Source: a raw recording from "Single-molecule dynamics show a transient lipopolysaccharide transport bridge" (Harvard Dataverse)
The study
Single dye-labelled subunits (LptA, B, C, D or E) of the machine that carries lipopolysaccharide (LPS) from the inner to the outer membrane are filmed in bacteria (live Escherichia coli, inferred). Other recordings measure spot lifetimes or test LptC variants or LpxC inhibition.

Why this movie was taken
It is one of several fast recordings of untreated cells, made to track each subunit. Yellow to white is LptC, the inner-membrane-anchored subunit (tag and dye unknown; 'wt' in the file name probably means wild type). TIRF lights only the cell side next to the coverslip. Blue is one inverted phase-contrast still taken about 21 s earlier and repeated in every frame: it cannot show change and may be slightly offset. No stimulus is recorded. 150 frames, 0.10 s apart, 0 to 15.2 s, the start of a 41 s recording; 30.7 µm square crop chosen for many spots, 0.080 µm per pixel, no scale bar or clock. Smoothed, static background subtracted, fixed contrast (brightest objects saturate), no bleach or drift correction. Spots can vanish by bleaching, blinking or leaving the lit zone; some may be dye on the glass. Brightness and counts cannot be compared between movies.

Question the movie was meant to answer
How do labelled LptC molecules behave in untreated cells: where are the spots, do they move or stay put, and how long can each be followed?

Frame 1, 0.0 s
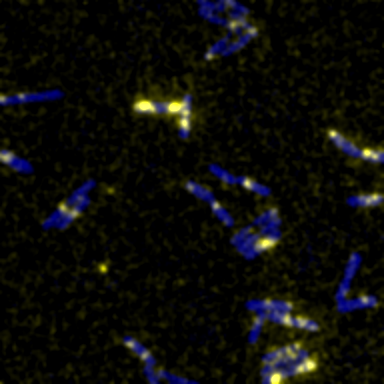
The cells, probably E. coli, are running the Lpt machine, which carries LPS made at the inner membrane across the periplasm to the outer surface. In the model established by other work, the ATPase LptB with LptF and LptG pulls LPS out of the inner membrane and hands it to LptC, which is held there by a single transmembrane helix. LptC's periplasmic domain passes it on to LptA, which bridges to LptD and LptE in the outer membrane. LptC could therefore be in two states: free or bound only to the inner-membrane complex, where it should diffuse, or locked into a bridge and held nearly still by the slow-moving outer-membrane translocon. Tracking single molecules can separate these, and how long they stay put would bear on bridge stability.

At the start, most cells show only a few separate LptC spots, at poles, along the flanks and, in two cell pairs, near the narrowed junction, with no single preferred site. One cell instead carries two saturated patches, probably many molecules or a clump, so it is a poor guide to single-molecule behaviour. Isolated spots away from any cell are probably dye on the glass, useful as immobile references. One frame cannot yet tell bound from mobile LptC.

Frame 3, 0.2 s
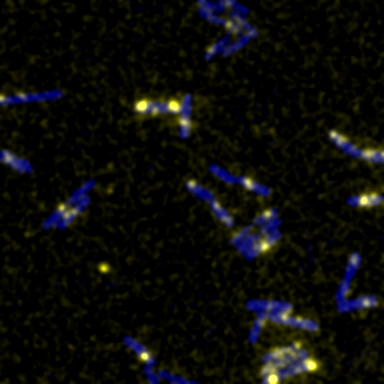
LptC already seems to show two behaviours, as expected if some molecules are held and others wander in the inner membrane. In one cell pair, a spot just beside the constriction holds its place in all three frames, as steadily as the bright reference spot off the cells, so it is a candidate for LptC locked into a bridge. Two steps are too few to be sure: single-helix inner-membrane proteins typically move only a few tenths of a micrometre in this time, about one spot width.

Elsewhere LptC signal redistributes within 0.1 to 0.2 s. In the neighbouring pair, a spot appears near one pole and then fades while the junction spot weakens. These could be molecules diffusing into and out of the lit zone, but blinking or bleaching would look similar. The two saturated patches become smaller and rounder yet stay at the cell's ends, which fits many molecules with some moving or bleaching.

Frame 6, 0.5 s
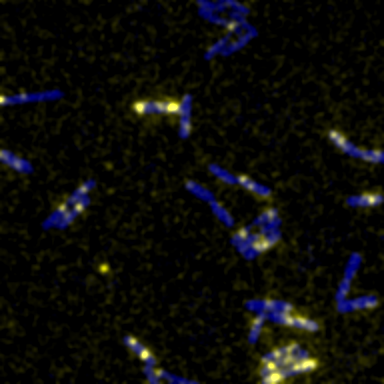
LptC is still redistributing through the inner membrane, and the spot proposed earlier as bridge-locked no longer looks firmly held. Beside the constriction, that LptC shifts about 0.5 µm toward the junction by 0.4 s and dims, while the dye spot off the cells stays fixed. As it moves, a second LptC focus becomes visible about 0.8 µm away on the far side. Slow diffusion of one molecule past another fits best, though a dye switching on at each place could mimic it.

Better candidates for held LptC are a mid-body spot in the lower-left cell, which dips in brightness and recovers at the same place, and one in the paired cells at left, which keeps its position as LptC beside it rearranges. Recovery in place suggests blinking rather than departure, but 0.3 s is still too short to prove bridge binding.

In the crowded lower-right group, one focus brightens, then gives way to signal spread along the cell, probably several mobile molecules. The neighbouring pair has lost its distinct spots, through bleaching, blinking or movement out of the lit zone.

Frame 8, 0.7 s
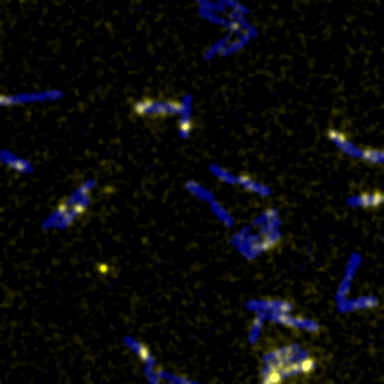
LptC continues to show held and mobile behaviour, and the strongest case for held molecules is now the paired cells at left. There, two LptC spots keep their places in all three frames while fainter signal around them flickers. That fits LptC locked into bridges, but 0.2 s more is still short.

Signal in the cell with two saturated patches changes fastest: one patch collapses to dim, spread signal within 0.1 s and the other fades over 0.2 s. Dispersal of mobile molecules, bleaching or loss from the lit zone could each explain this, and all argue against a stable aggregate. In the abutting cell, an LptC spot brightens nearly in place, probably a molecule settling or blinking on; transfer between cells is very unlikely, because their inner membranes are separate.

Beside the constriction, two LptC foci about 0.7 µm apart remain resolved. The outer one dims but keeps its place, so it is now the steadier of the two.

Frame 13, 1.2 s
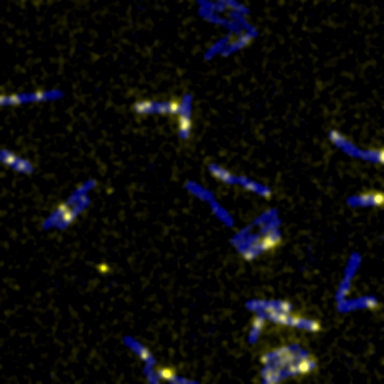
The LptC pool in one cell of the branched group is now plainly mobile, as expected for molecules loose in the inner membrane. One bright focus at 0.9 s becomes two, about 0.7 then 1.1 µm apart over the next 0.2 s. They then dim while LptC at the cell's pole brightens. Two molecules separating is likely, though new arrivals could mimic it.

Two LptC sites are now the best held candidates. The mid-body LptC in the lower-left cell stays within about 0.15 µm for the whole 0.5 s while dimming. One LptC in the paired cells at left has kept its place within about 0.1 µm since the start. Both are consistent with bridges. In the cell adjoining the first, another LptC focus brightens and drifts about 0.5 µm.

The second site in the paired cells at left fares differently: it empties, and a spot appears about 1 µm away, as mobile LptC or another dye would look.

The off-cell dye fades for about 0.2 s and recovers in place, so even immobile dye blinks; brief disappearances need not mean LptC unbinding.

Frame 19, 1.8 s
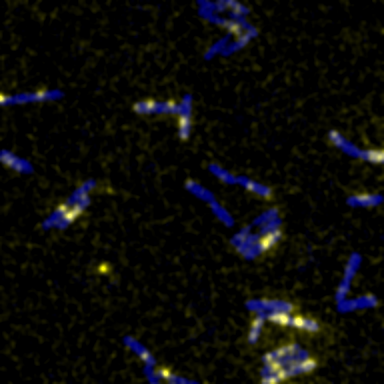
Some LptC now stays put long enough to make bridge binding plausible. In the lower-left pair, the mid-body LptC has kept its site since the start, and so has one LptC in the paired cells at left. A second focus in those paired cells, bright since 1.0 s, stays within about 0.2 µm. In the cell adjoining the mid-body site, the focus that drifted about 0.5 µm earlier stays within about 0.2 µm for 0.6 s. A wandering molecule captured by a complex would look like this, though a clump or one molecule replacing another at the same site could too.

The branched group holds both kinds of LptC: from 1.3 s one focus stays within about 0.2 µm, a second, about 1.3 µm away, fades and returns at nearly the same place, and the polar signal weakens. So its LptC is not all mobile, as I implied.

Elsewhere LptC remains mobile. In the cell at the right edge, a bright focus spreads within 0.2 s, reappears about 0.8 µm along the cell, then fades, which suggests diffusion. The saturated focus in the crowded group disperses or bleaches by 1.6 s. The off-cell dye again dims and recovers in place.

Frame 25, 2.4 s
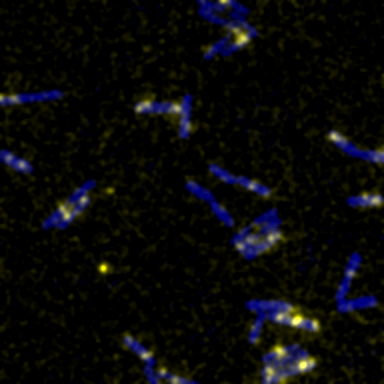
LptC held at a few sites now outlasts a full second, while most of its neighbours keep moving, as expected if a minority sits in bridges and the rest diffuses in the inner membrane. The lower-left mid-body LptC and one LptC in the paired cells at left have marked the same sites for the full 2.4 s, the latter moving less than 0.1 µm. Dimmer LptC beside the upper central constriction, the outer of the two foci there, also keeps its place. In the cell adjoining the mid-body site, the focus stays put for about 1.1 s before fading by 2.4 s. Bleaching, blinking or release could end it, so this is not a bridge lifetime.

In the branched group, one focus stays within about 0.2 µm while its brightness swings strongly, probably mobile LptC passing over a held molecule. The second focus there fades without clearly returning, weakening my case that it was held.

In the stacked cells, a focus holds for 0.2 s, then disperses or bleaches by 2.2 s; LptC briefly brightens about 1 µm away, perhaps a different molecule. In the top group, LptC brightens at 2.2 s and stays there, possibly a new capture.

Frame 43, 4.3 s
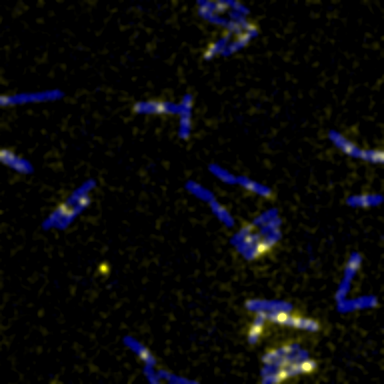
Several LptC sites now persist for seconds, which fits bridge binding better than free diffusion. In the paired cells at left, one LptC has stayed within about 0.1 µm for 4.3 s with no dark gap. Its neighbour kept its site within about 0.2 µm from 1.0 to about 3.9 s and then left or went dark. In the stacked cells, a dim LptC focus has stayed at one place since about 2.3 s, and the lower-left mid-body site is still marked, though molecules may have replaced one another.

In the branched group, one focus keeps its site from 1.3 s to about 4 s, then elongates, leaving only spread signal at 4.3 s. Release back into the inner membrane is one reading, but bleaching with mobile LptC nearby would look similar. The second focus there stays within about 0.2 µm and brightens strongly by 4.0 s, so I was wrong to doubt it. Extra LptC arriving, or unblinking, could explain the brightening.

In the right-edge cell, LptC signal shifts about 0.6 µm, then stays within 0.1 µm for about 0.9 s before fading, as capture would look. The top-group focus is lost by 3.1 s, weakening that capture.

A faint off-cell dye spot vanishes by 3.4 s without returning, probably bleached, so disappearance alone cannot time unbinding.

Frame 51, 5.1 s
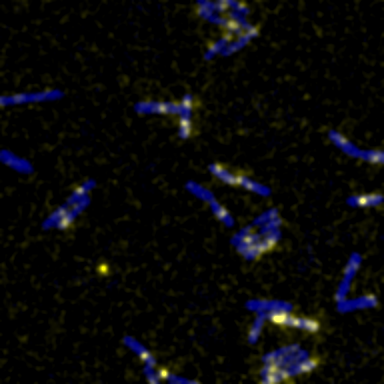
LptC at one branched-group site has not been lost, so my reading of release was premature. Signal there brightens again by 4.4 s at the same place and stays within about 0.1 µm to 5.1 s. An LptC held in a bridge, blinking while mobile molecules pass over it, would look this way, though replacement is possible. The second focus elongates and wanders up to 0.4 µm before brightening, so it probably mixes held and mobile LptC.

The clearest release-like event is in the paired cells at left. LptC that had kept its site since the start dims at 4.5 s, then reappears by 4.6 s and drifts about 0.4 µm along the cell by 5.1 s. A molecule let go by its bridge would look like this, but its dye could have gone dark as another molecule arrived.

In the lower-left pair, the mid-body site has now lasted the full 5 s. In the adjoining cell, LptC appears abruptly at 4.6 s and drifts only about 0.25 µm by 5.1 s, perhaps a new capture or a dye switching on.

Mobile LptC is clear elsewhere. In the branched group's side arm, a focus shifts about 0.6 µm, then vanishes. In the stacked cells, a bright focus gives way to two, about 1.3 µm apart, then fades, through dispersal or bleaching.

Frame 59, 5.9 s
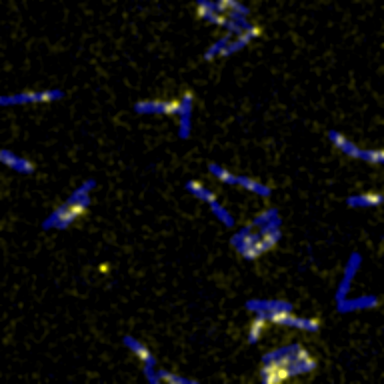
LptC keeps exchanging between brief stops and longer holds, with most sites now turning over in well under a second. In the stacked cells, LptC forms a saturated focus by 5.4 s, stays within about 0.2 µm and disperses by 5.8 s. That is probably several mobile molecules overlapping, or a short pause too brief to call a bridge. In the right-edge cell, LptC moves about 1 µm along the cell between 5.1 and 5.9 s, at times smearing or doubling, as mobile molecules would.

The lower-left mid-body site remains the best bridge candidate, still marked after 5.9 s. In its adjoining cell, LptC that appeared at 4.6 s splits and spreads by 5.5 s, so that possible capture lasted under a second. In the upper cell of the top group, LptC lights up at one pole at 5.5 s and stays there, possibly a new capture.

The bright branched-group focus elongates and dims while LptC rises in the side arm; release into the inner membrane is possible, but these are probably separate cells, so transfer is unlikely. The off-cell dye again dims and recovers, a reminder that blinking alone can mimic such losses.

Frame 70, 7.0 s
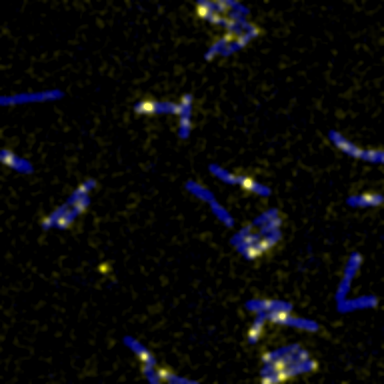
LptC held at several sites persists while the mobile pool around it reshuffles. In the branched group, the focus I suspected of releasing at 5.9 s kept its site, so release now looks unlikely. It often resolves into two foci about 0.4 µm apart, then condenses to one at 7.0 s, as if two slow molecules, or one held and one mobile, shared this spot.

In the top group, LptC keeps two sites: a pole of the upper cell, held for the full 1.1 s and brightening from 6.8 s, and the sharp corner where two cells meet, marked apart from a dip near 6.2 s. Beside the constriction of the upper central pair, another focus stays within about 0.25 µm and saturates at 7.0 s, over the outer site marked there since the first second. These could be bridge-bound LptC joined by mobile molecules or dye unblinking. The lower-left mid-body site has now lasted 7 s.

In contrast, LptC at the end of a branched-group arm brightens at 6.1 s and fades by 6.5 s. In the paired cells at left, a focus glides about 1 µm toward a pole between 6.5 and 7.0 s. Both foci in the lower central pair vanish within 0.2 s and stay absent, probably through bleaching or diffusion out of the lit zone.

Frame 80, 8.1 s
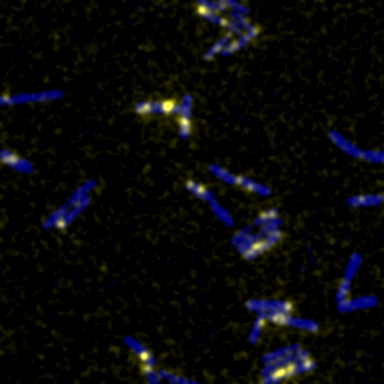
LptC in the T-shaped pair now shows how quickly a saturated focus can reorganise. Its focus near the far pole loosens into two about 0.6 µm apart by 7.3 s. A separate LptC focus gathers nearer the junction by 7.8 s, while the old site is still bright. It brightens and shifts about 0.4 µm by 8.1 s as the old site dims. Several mobile LptC molecules meeting and parting is likely, but dyes switching on could look similar.

In the branched group, the long-lived focus stays bright to 7.8 s, then drops within 0.1 s to dim, spread signal. Its extra brightness therefore probably came from overlapping molecules.

Beside the upper central constriction, the saturated focus disperses or bleaches by 7.3 s, but it uncovers two dimmer LptC foci about 1.1 µm apart that keep their places from 7.5 to 8.1 s. The outer lies on the site marked there before, so that bridge candidate survives. In the lower central pair, LptC reappears at one pole by 7.5 s, so the earlier disappearance did not leave the cell without fluorescent LptC.

The lower-left mid-body site, marked for the full 8.1 s, and the top-group pole site, held for about 2.6 s, remain bridge candidates. The off-cell dye disappears between 7.9 and 8.1 s, by bleaching or blinking, so abrupt loss alone still cannot report unbinding.

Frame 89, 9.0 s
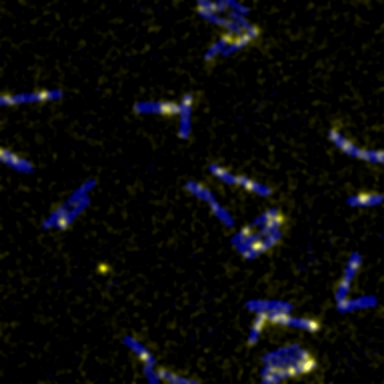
LptC that gathered near the junction of the T-shaped pair shows a short hold: it keeps its site within about 0.2 µm from 8.1 to 8.8 s, then dims and spreads along the cell by 9.0 s. A temporary capture would look like this, but its saturated brightness suggests several overlapping molecules, some bleaching or leaving. LptC at the far pole of that cell is lost too.

In the paired cells at left, LptC stays within about 0.2 µm for 0.9 s despite a dip at 8.4 s. The lower-left mid-body site remains marked after 9 s, still the strongest bridge candidate. The top-group pole site loses about half its brightness near 8.6 s but is not emptied, so LptC has now been there for about 3.5 s. One dye of two bleaching, or a mobile molecule leaving a held one, would look this way. The two foci beside the upper central constriction also keep their places.

In the lower central pair, LptC dims near the pole at 8.8 s as a spot appears about 2 µm away, too far for one diffusing membrane protein in 0.1 s, so probably a different molecule. The off-cell dye returns in place by 8.6 s: its earlier loss was blinking, not bleaching.

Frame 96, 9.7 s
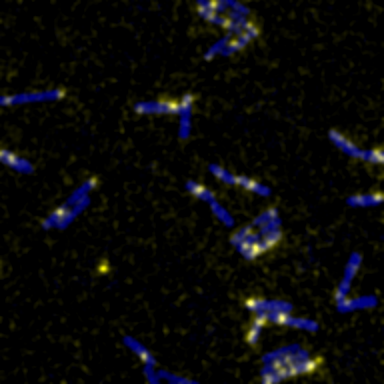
LptC pauses at new places while other sites empty, a turnover that fits a mobile inner-membrane pool sampled by occasional holds. The clearest apparent capture is in the paired cells at left. As one hold fades by 9.2 s, LptC lights up in what is probably the adjoining cell at 9.1 s, glides about 0.3 µm over 0.4 s, then stays within about 0.1 µm to 9.7 s. It lies about 0.2 µm from no earlier steady focus in the last few seconds, so a newly arrived molecule is likely, though 0.2 s of rest proves no bridge.

In the branched group's side arm, spread LptC signal gathers into one focus by 9.2 s and stays within about 0.2 µm to 9.7 s, as capture would look. The arm-tip focus saturates at 9.1 s and is gone by 9.4 s, while LptC brightens at a pole of the upper cell from 9.6 s, probably a separate pool.

In the stacked cells, one focus has stayed within about 0.2 µm since 8.1 s, even as LptC at the far pole is lost by 9.2 s. Near the pole in the lower central pair, LptC recovers and holds for about 0.6 s, so its earlier fading did not end there. The lower-left mid-body and top-group pole sites persist.

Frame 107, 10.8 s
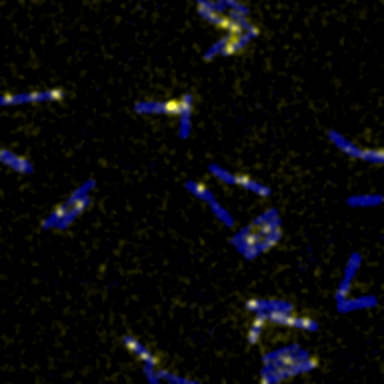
LptC continues to make holds of about a second or more, and one now follows an apparent move. In the upper central pair, the outer site that had been marked since the first second empties at about 9.9 s as an LptC focus appears to shift about 0.6 µm toward the constriction, then stays within about 0.1 µm from 10.2 to 10.8 s. Release from one complex and capture by another would look like this, though several foci overlap for 0.2 s and a second molecule is possible. LptC at a third site, beside the constriction, stays marked throughout.

Near the pole of the lower central pair, LptC has marked its site for about 2.7 s, with a dip near 8.9 s. The LptC that settled in the paired cells at left has kept its place for more than 1 s. The lower-left mid-body site is still marked after 10.8 s.

Saturated foci probably contain several molecules. In the stacked cells, one repeatedly resolves into two foci 0.7 to 0.9 µm apart before that brightness is lost at 10.8 s. A focus at a pole in the bottom group flares at 10.1 s and disappears by 10.6 s. In the T-shaped pair, a marked site saturates from 10.4 s.

The off-cell dye blinks off, returns and disappears again, so these losses still cannot time release.

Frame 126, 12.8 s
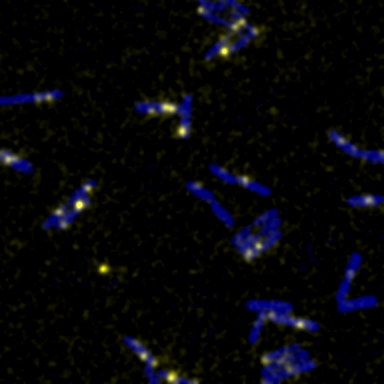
LptC is held for longer at a few sites while the mobile pool around them keeps turning over. In the upper central pair, the focus beside the constriction has kept its site from 10.2 s to 12.8 s, elongating briefly at 11.4 s. A captured molecule passed by mobile ones would look this way, so it is a good bridge candidate. Two sites in the paired cells at left stay put throughout, one saturating by 12.8 s through extra LptC or unblinking. The lower-left mid-body site is still marked, and a second, dimmer LptC about 1 µm from it, which lit up at 10.8 s, has kept its place for 2 s. The pole and corner sites in the top group also persist.

In the T-shaped pair, the saturated focus is lost by 11.4 s, leaving three LptC foci about 1.1 µm apart along the same cell. The one at the pole and the one nearest the junction stay within about 0.2 µm for about 1 s, so a few of the overlapping molecules were probably held while others dispersed or bleached. In its neighbour, LptC shows at one pole, vanishes by 12.1 s and returns by 12.8 s.

Near the pole of the lower central pair, the hold ends by 11.4 s after about 3 s. The off-cell dye is nearly dark at 12.4 s and bright at 12.8 s, so blinking could still explain such losses and returns.

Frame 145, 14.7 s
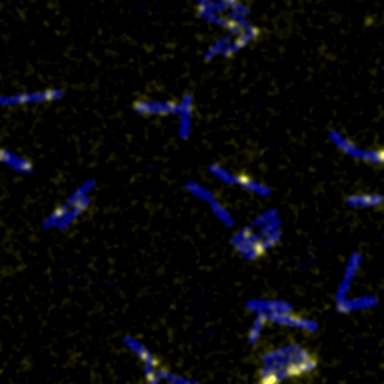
LptC is now held beside the upper central constriction for about 4.5 s: since 10.2 s that focus has stayed within about 0.2 µm, though it brightens strongly until 14.4 s and then dims. A bridge-bound molecule overlapped by mobile ones would look this way, but replacement is possible. One LptC in the paired cells at left has kept its site for about 5 s with no dark gap, while the second there drifts and is lost after 14.6 s. The lower-left mid-body site is still marked after almost 15 s. One dye might last that long, because LptC signal in the cells has fallen by only about a quarter, but replacement is not excluded.

In the branched group, LptC gathers into two foci near the junction by 13.7 s, leaves one by 14.1 s and only spread signal by 14.7 s, as a brief overlap of mobile molecules would. A focus at the side-arm tip stays put from 13.4 to 14.1 s and then dims without clearly leaving, a possible capture.

Along the bottom group's lower edge, LptC brightens sharply by 14.4 s, probably several molecules arriving or dyes switching on.

LptC relights at the same site in the top group and at one pole of the T-shaped pair. The off-cell dye also blinks, so neither shows rebinding.

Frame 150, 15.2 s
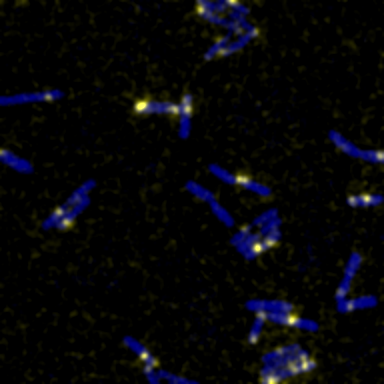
LptC still shows brief excursions in a mobile pool alongside a few lasting holds. In the branched group, a focus forms by 15.0 s, smears at 15.1 s and is compact again at 15.2 s about 0.9 µm along the cell, as a fast-diffusing molecule would look, though a second dye switching on could mimic it. In the T-shaped pair, LptC drifts about 0.5 µm toward the junction over 0.2 s, while the far pole flares abruptly, probably through overlap or unblinking.

The focus beside the upper central constriction has now lasted about 5 s, but it repeatedly elongates, so it probably includes a mobile LptC or a second molecule. The lower-left mid-body site stays marked after 15 s, and one site in the paired cells at left persists while LptC appears beside it from 15.0 s. The bottom group's flare largely subsides by 14.9 s.

Persistent sites fit bridge binding, but blinking and replacement prevent timing how long single molecules stay bound.

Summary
LptC is the inner-membrane-anchored subunit that, from other work, takes LPS from LptB2FG and passes it to LptA on the way to LptD/E. It should diffuse when outside a bridge and stay nearly still within one; in another system, a bridge to outer-membrane proteins does slow the inner-membrane protein TolA (PMC5852019). Over 15.2 s the untreated cells showed both kinds of behaviour. LptC signal in the cells fell by about a quarter, probably through bleaching, without an obvious change in behaviour. Much of the signal gathered, spread or vanished within 0.1 to 0.5 s, as in the branched group at 0.9 to 1.2 s and 15.0 to 15.2 s. A minority of sites lasted for seconds: the lower-left mid-body site throughout, two top-group sites from about 6 s to the end, the outer site beside the upper central constriction to about 9.9 s, and sites in the paired cells at left from 0 to 4.3 s and from about 9.5 s to the end. Several of these moved barely more than the dye stuck to the glass. Mobile molecules occasionally captured by a bridge would explain this mixture. Saturated foci, such as those in the T-shaped pair at 0.0 s, probably contained several molecules, so they say little about single LptC.

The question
Partly answered. LptC spots lie at poles, along flanks and near constrictions, with no single site shared by all cells. Both mobile and held behaviour are visible: LptC shifts or spreads in the branched group (0.9 to 1.2 s), while the lower-left mid-body site is still marked at 0.0, 1.2, 5.9, 9.7 and 15.2 s. Of spots that can be followed for more than one frame, half are lost within about 0.4 s and about four in five within 1 s; roughly a dozen or more sites last 4 to 15 s. Two other untreated LptC recordings give nearly the same proportions. In one LptD recording, spots typically step about half as far per frame, as expected for the outer-membrane anchor. These are site durations, not bridge lifetimes. The off-cell dye blinked repeatedly and is dark at 15.2 s, so disappearance cannot report unbinding, although the steadiest LptC sites showed no such dark gaps. Crowding also makes molecular identity uncertain, and no frame shows that a held LptC is bound to LptA or LptD.

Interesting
First, the lower-left mid-body site lasts the whole movie without going dark. It could be one stable bridge, a translocon that recaptures LptC, or a local cluster. I am confident the site persists, but not that one molecule does. Sparser labelling with photobleaching-step counts, plus a second colour on LptD, would separate these.

Second, LptC sometimes appears to move 0.3 to 0.7 µm and then stop: in the right-edge cell near 3.1 s (0.9 s hold), in the paired cells at left from 9.1 to 9.5 s (hold to the end), and in the upper central pair from 9.9 to 10.2 s (hold to the end). In the last case the move begins as a site marked for about 10 s empties, as release and recapture would look. Confidence is low to moderate, because a second dye switching on looks the same. Faster, sparse tracking with LptD marked, and with LptA depleted, should show whether stops coincide with translocons and become rarer.

Third, the far pole of the T-shaped pair is saturated at 0.0 s and flares again at 15.2 s. LptC could return there repeatedly, or the curved pole could simply collect overlapping signal. Confidence in polar preference is low. A uniformly distributed inner-membrane control and many-cell position maps would test it.

